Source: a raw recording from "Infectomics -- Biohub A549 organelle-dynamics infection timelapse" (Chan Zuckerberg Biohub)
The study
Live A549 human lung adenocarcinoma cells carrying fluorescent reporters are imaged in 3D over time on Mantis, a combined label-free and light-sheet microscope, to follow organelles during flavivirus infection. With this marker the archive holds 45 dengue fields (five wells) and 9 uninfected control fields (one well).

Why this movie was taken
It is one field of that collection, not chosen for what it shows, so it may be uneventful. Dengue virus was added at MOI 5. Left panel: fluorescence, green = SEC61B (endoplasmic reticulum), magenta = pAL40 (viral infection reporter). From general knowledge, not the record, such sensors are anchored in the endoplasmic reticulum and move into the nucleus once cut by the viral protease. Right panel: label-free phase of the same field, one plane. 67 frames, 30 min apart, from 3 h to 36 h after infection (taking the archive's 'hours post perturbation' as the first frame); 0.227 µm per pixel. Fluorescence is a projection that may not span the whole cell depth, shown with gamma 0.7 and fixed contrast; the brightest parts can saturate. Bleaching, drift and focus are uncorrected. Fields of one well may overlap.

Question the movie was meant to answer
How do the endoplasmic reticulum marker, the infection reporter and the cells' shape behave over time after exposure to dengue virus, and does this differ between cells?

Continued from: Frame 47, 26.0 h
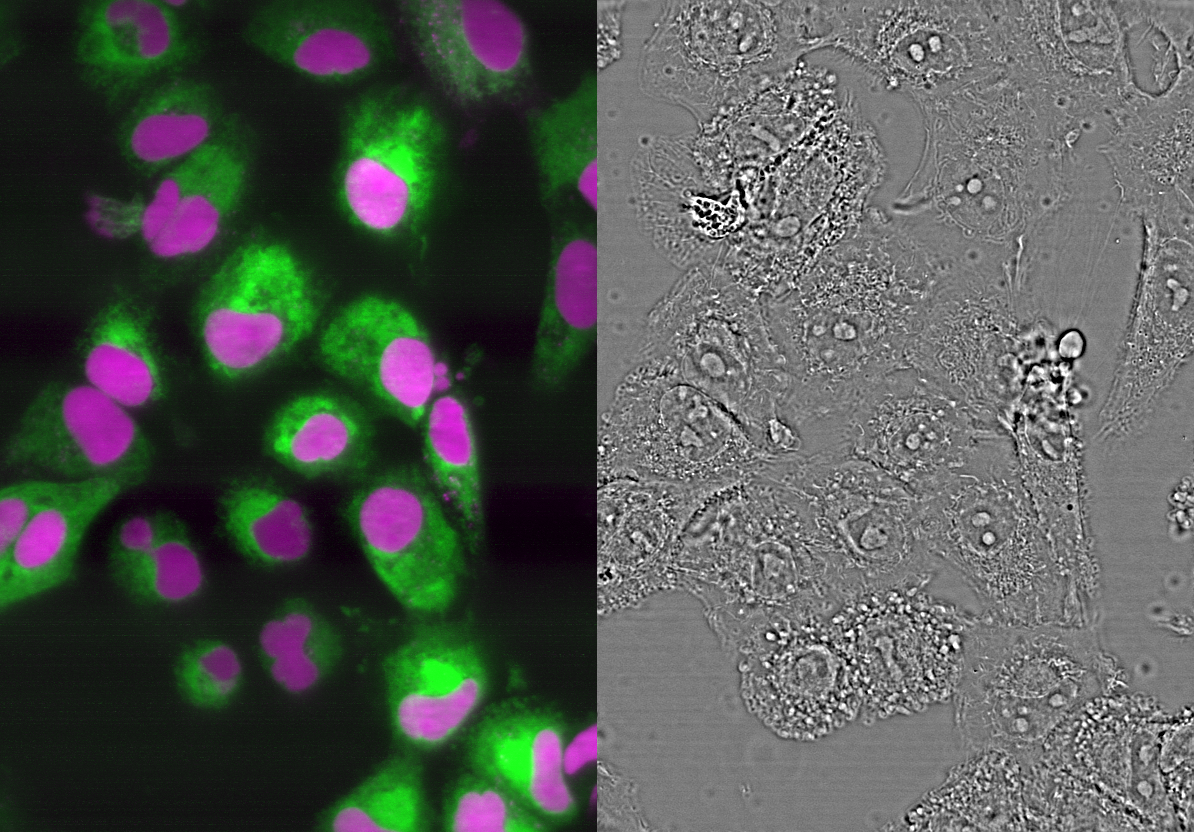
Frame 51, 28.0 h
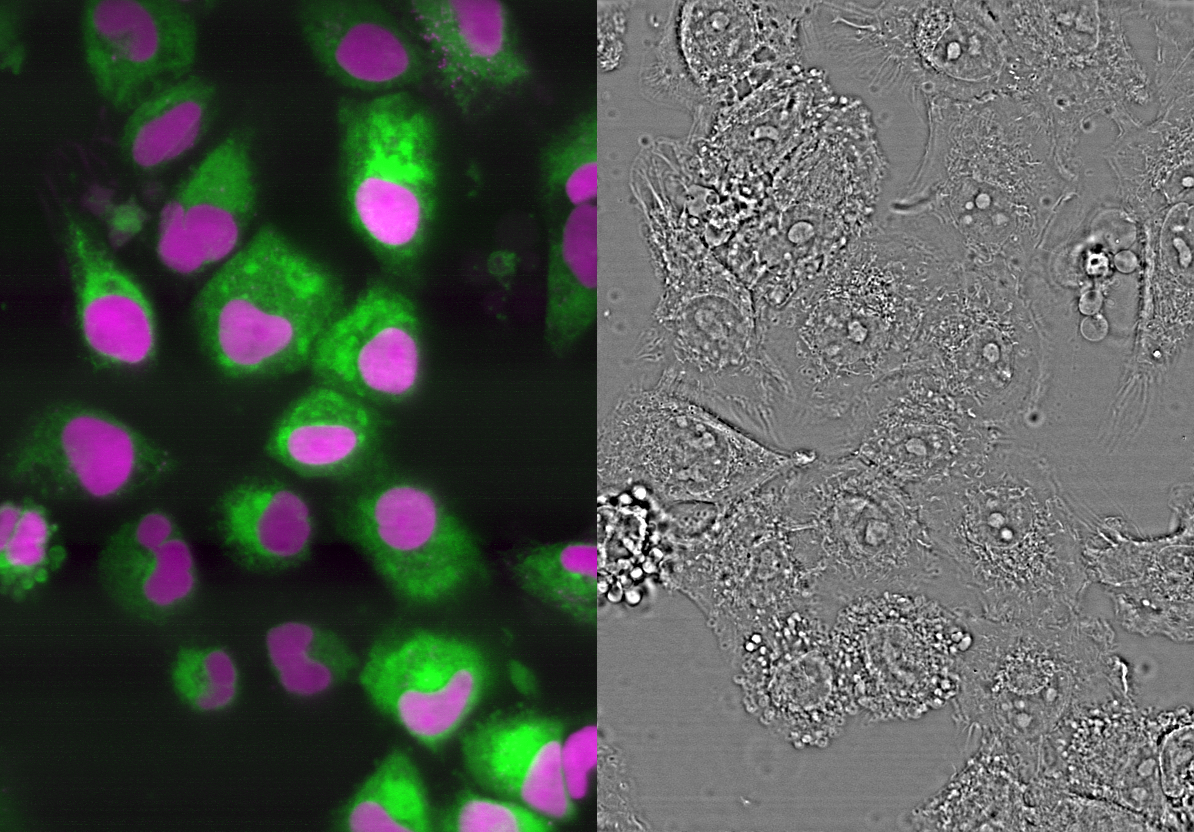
Protease-positive cells are dying one by one, not in a wave, and sisters differ in fate. The cell that fragmented at 26 h is by 26.5 h a detached cluster with large, clear balloons holding faint pAL40, whose signal fades by 28 h; its membrane is probably failing, as in secondary necrosis. Its presumed sister stays whole, crawls away with an intact, pAL40-bright nucleus and almost leaves view. At the left edge, the binucleate-looking cell, reporter-positive since about 10 h, is still spread at 27.5 h but by 28.0 h has contracted into a blebbing mass with close-set nuclear lobes. Apoptosis is likely, although mitosis can look similar.

The coarsely granular lower pair survives, so granularity predicts death poorly.

In the bottom cell above the corner pair, the dense ER beside the nucleus loosens from 27 h while the nucleus stays bent, so the "persistent" form I described at 21.5 h is also reversible here. In the left SEC61B-rich daughter, the coarse ER gives way by 27.5 h to an even, spread cytoplasm in which several compact, rounded SEC61B-dense bodies remain. That looks like sorting of ER into dense bodies rather than simple dispersal; stacked membrane is one possibility.

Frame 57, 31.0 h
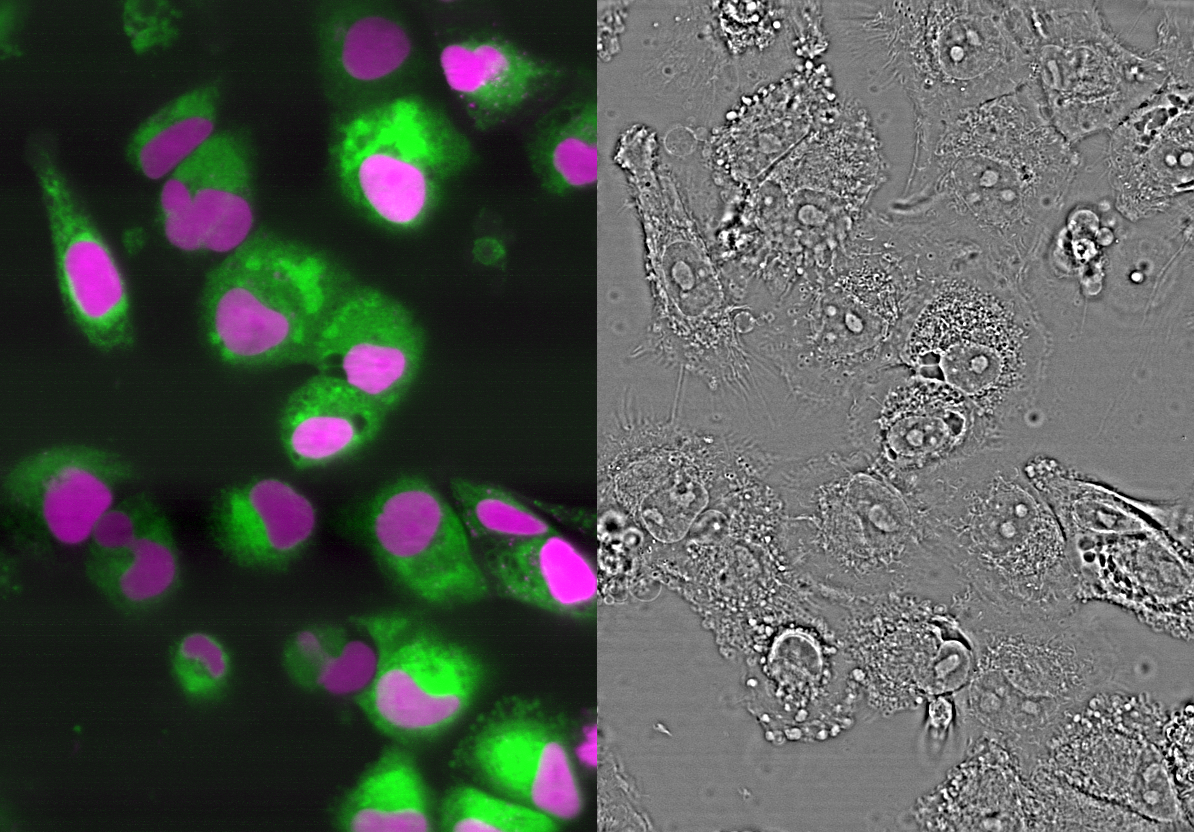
Death continues cell by cell among protease-positive cells, while others develop vacuoles. The binucleate-looking cell at the left edge produces no daughters and loses its nuclear pAL40 by about 30 h, so apoptosis now fits better than mitosis. The upper-left cell, loaded since about 10 h, collapses into blebs at 29.0 h and swells into a clear balloon by 29.5 h. By 31.0 h only an SEC61B remnant remains, suggesting secondary membrane failure.

The two SEC61B-rich daughters born at 23.5 h acquire growing cavities beside their nuclei from 29.5–30 h, and strongly vacuolated cells come in at the right. Where fluorescence resolves them, the cavities exclude SEC61B and pAL40 and could be swollen endosomes or dilated ER; Zika induces ER-derived vacuoles in other work [PMC6971992]. In the left SEC61B-rich daughter, the rounded ER bodies enlarge and merge without cavities.

The upper-right cell contracts and spills its nuclear pAL40 at 30.0 h. By 30.5 h a small nucleus is reloading, and by 31.0 h it is lobed, with elongated nucleoli where none were clear half an hour before. This fits mitosis better than nuclear rupture, either failed or with a sister outside the field.

The lower granular pair's nuclei deform and their phase contrast sharpens, probably late stress.

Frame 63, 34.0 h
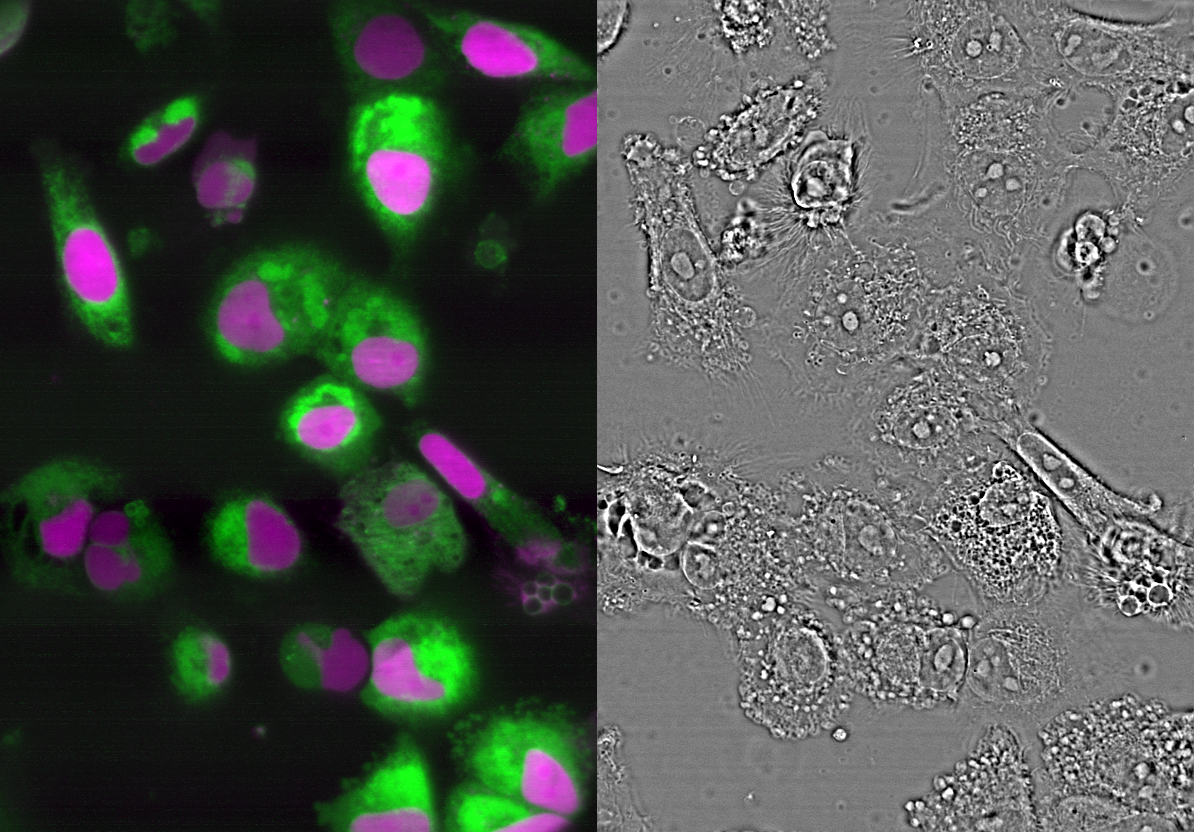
Vacuolation now has two outcomes among protease-positive cells: recovery or collapse. In the lower-right pair, one cell's cavities enlarge and crowd its cytoplasm, its nucleus becomes angular by 32.5–33.0 h, and by 34.0 h only faint pAL40 and large clear vesicles remain. Its partner stretches away with an intact, bright nucleus. By contrast, the two lower SEC61B-rich cells lose most of their cavities by 33.5–34.0 h, and a cell at the upper-right edge loses large ones between 33.5 and 34.0 h, so the vacuoles I noted at 31 h were largely reversible there. New cavities indent a nucleus at the left edge.

The cell beside the collapsing one changes within half an hour: at 34.0 h its nucleus is smaller and dimmer, pAL40 spreads through a frayed ER, and its cytoplasm becomes foamy. Loss of the nuclear barrier in a dying cell is likely. The lobed-nucleus cell at the upper left also contracts onto retraction fibres and blebs, probably apoptosis, though mitosis is not excluded. Its neighbour shrinks.

The upper-right cell that reloaded pAL40 at 31 h spreads around one smooth nucleus, so it survived; the nuclear lobes did not lead to death.

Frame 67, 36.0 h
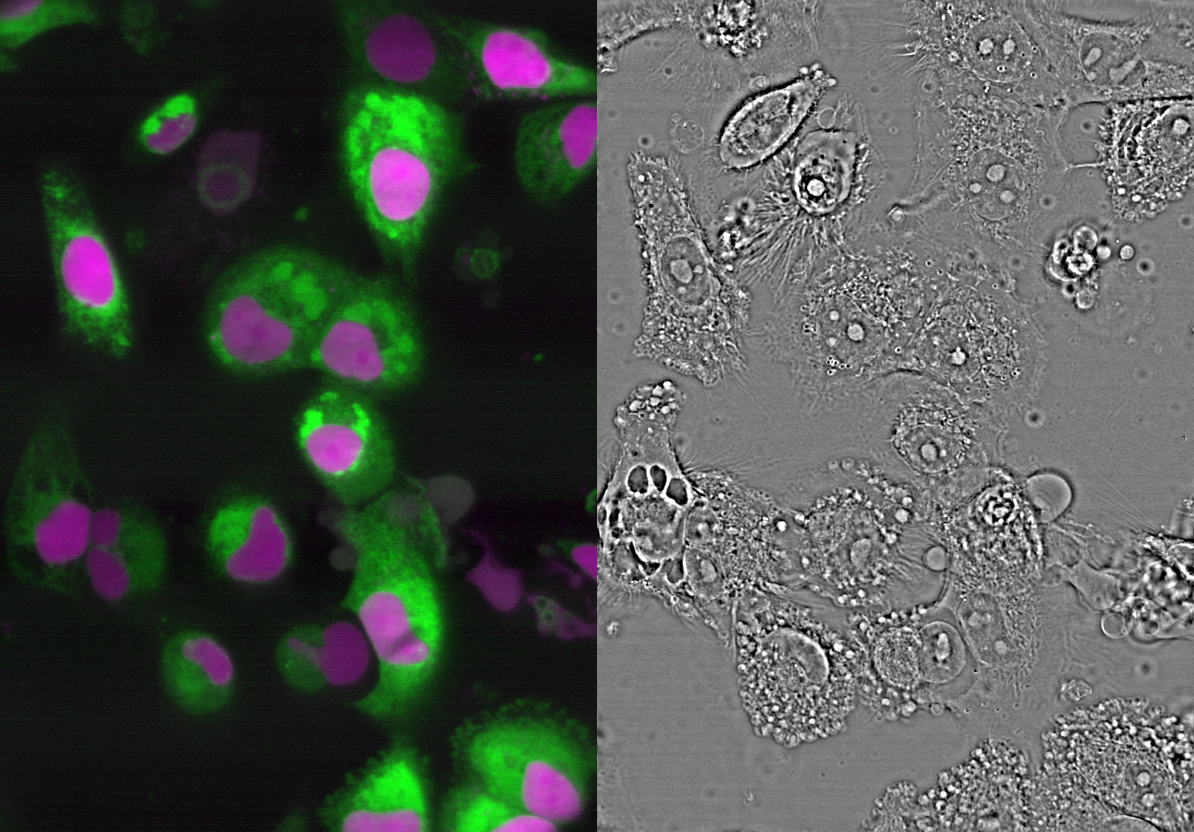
Death here now ends in membrane failure, while adjacent protease-positive cells remain intact. The foamy cell contracts and dims at 34.5 h, and by 35.0 h only a ghost nucleus and a shred of ER remain. By 36.0 h clear balloons surround its crumpled nucleus, so lytic death or secondary necrosis is likely. Its SEC61B-rich neighbour below spreads into the vacated space with its folded nucleus still holding pAL40. The contracted upper-left cell forms no daughters and fades to a rounded ghost, which settles my 34 h doubt in favour of death over mitosis.

The left-edge cell's cavities enlarge around an intact nucleus as it elongates. In the lowest cell of the SEC61B-rich group, the ER crescent breaks into dense clumps; viral remodelling or overexpression stacking could explain this.

Across the movie, pAL40 release came first, often followed by division, and death came many hours later in only some cells. This field alone cannot attribute those deaths to dengue.

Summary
Dengue translates and replicates its RNA at the ER, and pAL40 probably reports the viral protease by leaving the ER for the nucleus once cut. At 3–5 h SEC61B forms a continuous network and nuclei hold only dim pAL40. The adjoining upper-left pair probably switches first, from about 6 to 8 h. By 13 h most nuclei are loaded, while two SEC61B-rich sisters born at 9.5 h remain dim; they switch gradually over about 13–17 h, one some 1–1.5 h behind the other. Release stops neither crawling nor division: positive cells divide at 11–13, 18 and 23.5 h, and their daughters soon reload their nuclei. From about 18 h, ER in some cells gathers into dense juxtanuclear masses, several of which later disperse. Clear death begins at 26 h and proceeds cell by cell, through blebbing, fragmentation and ballooning. One cell forms a transient cavity near 20 h; vacuoles become common from about 29.5 h. At 36 h ghosts and debris lie beside cells with intact, loaded nuclei.

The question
The movie answers this partly. The reporter's course is clear: cytoplasmic at 3 h, nuclear in most cells by 13 h and in essentially all whole cells in view by 18 h. In two uninfected fields of the same experiment nuclei stay poor in pAL40 to 36 h, even after division, and a dengue field from another well switches on nearly the same schedule, so release depends on infection. Cells differ in timing, even between sisters (13.0–16.5 h), and in fate: at 26 h one spindle cell fragments while its presumed sister stays whole. ER changes are later and inconsistent, with clumps or crescents in some cells (18–36 h) and little change in others. Shape changes mix migration, mitosis, granularity and death, so shape alone is a poor infection readout; the controls also show granular cells, notched nuclei with denser ER beside them, and vacuoles in one binucleate cell. Cell cover falls from about half the field at 21 h to just over a third at 36 h, and declines in the other dengue field too, while the controls stay crowded. That fits infection-linked loss, but one control well and no viral or death stain leave the cause of any single ER change or death open.

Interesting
1. Protease-positive cells divide, and their daughters reload pAL40 within about one frame (18.0–18.5 h). Uninfected cells divide without loading, so mitosis alone does not cause it. Division could therefore pass infection on, although inherited cleaved reporter alone would also load nuclei. I am confident of the division, not of viral inheritance. Lineage tracking with viral RNA or NS3 staining of sisters would test it.

2. Dense ER beside indented nuclei can disperse within half an hour (21.0–21.5 h). This suggests motor-driven gathering or weak stacking rather than a fixed replication compartment. In the same cell, compact rounded SEC61B-dense bodies later form by about 27.5 h and last to 36 h, so a more stable form may follow. Confidence is moderate, since SEC61B overexpression could contribute. Controls matched for SEC61B level, centrosome and Golgi markers, dsRNA staining and correlative electron microscopy would separate these.

3. Cavities excluding SEC61B and pAL40 shrink in at least three cells by 34 h, yet precede collapse in another. The cell with the 20 h cavity recovered, then died at about 28 h. Vacuolation may be a stress state that cells can survive. The reversal is fairly clear; the cavities' origin is unknown. Endosomal and ER-lumen markers, with PIKfyve or protease inhibitors, would help.

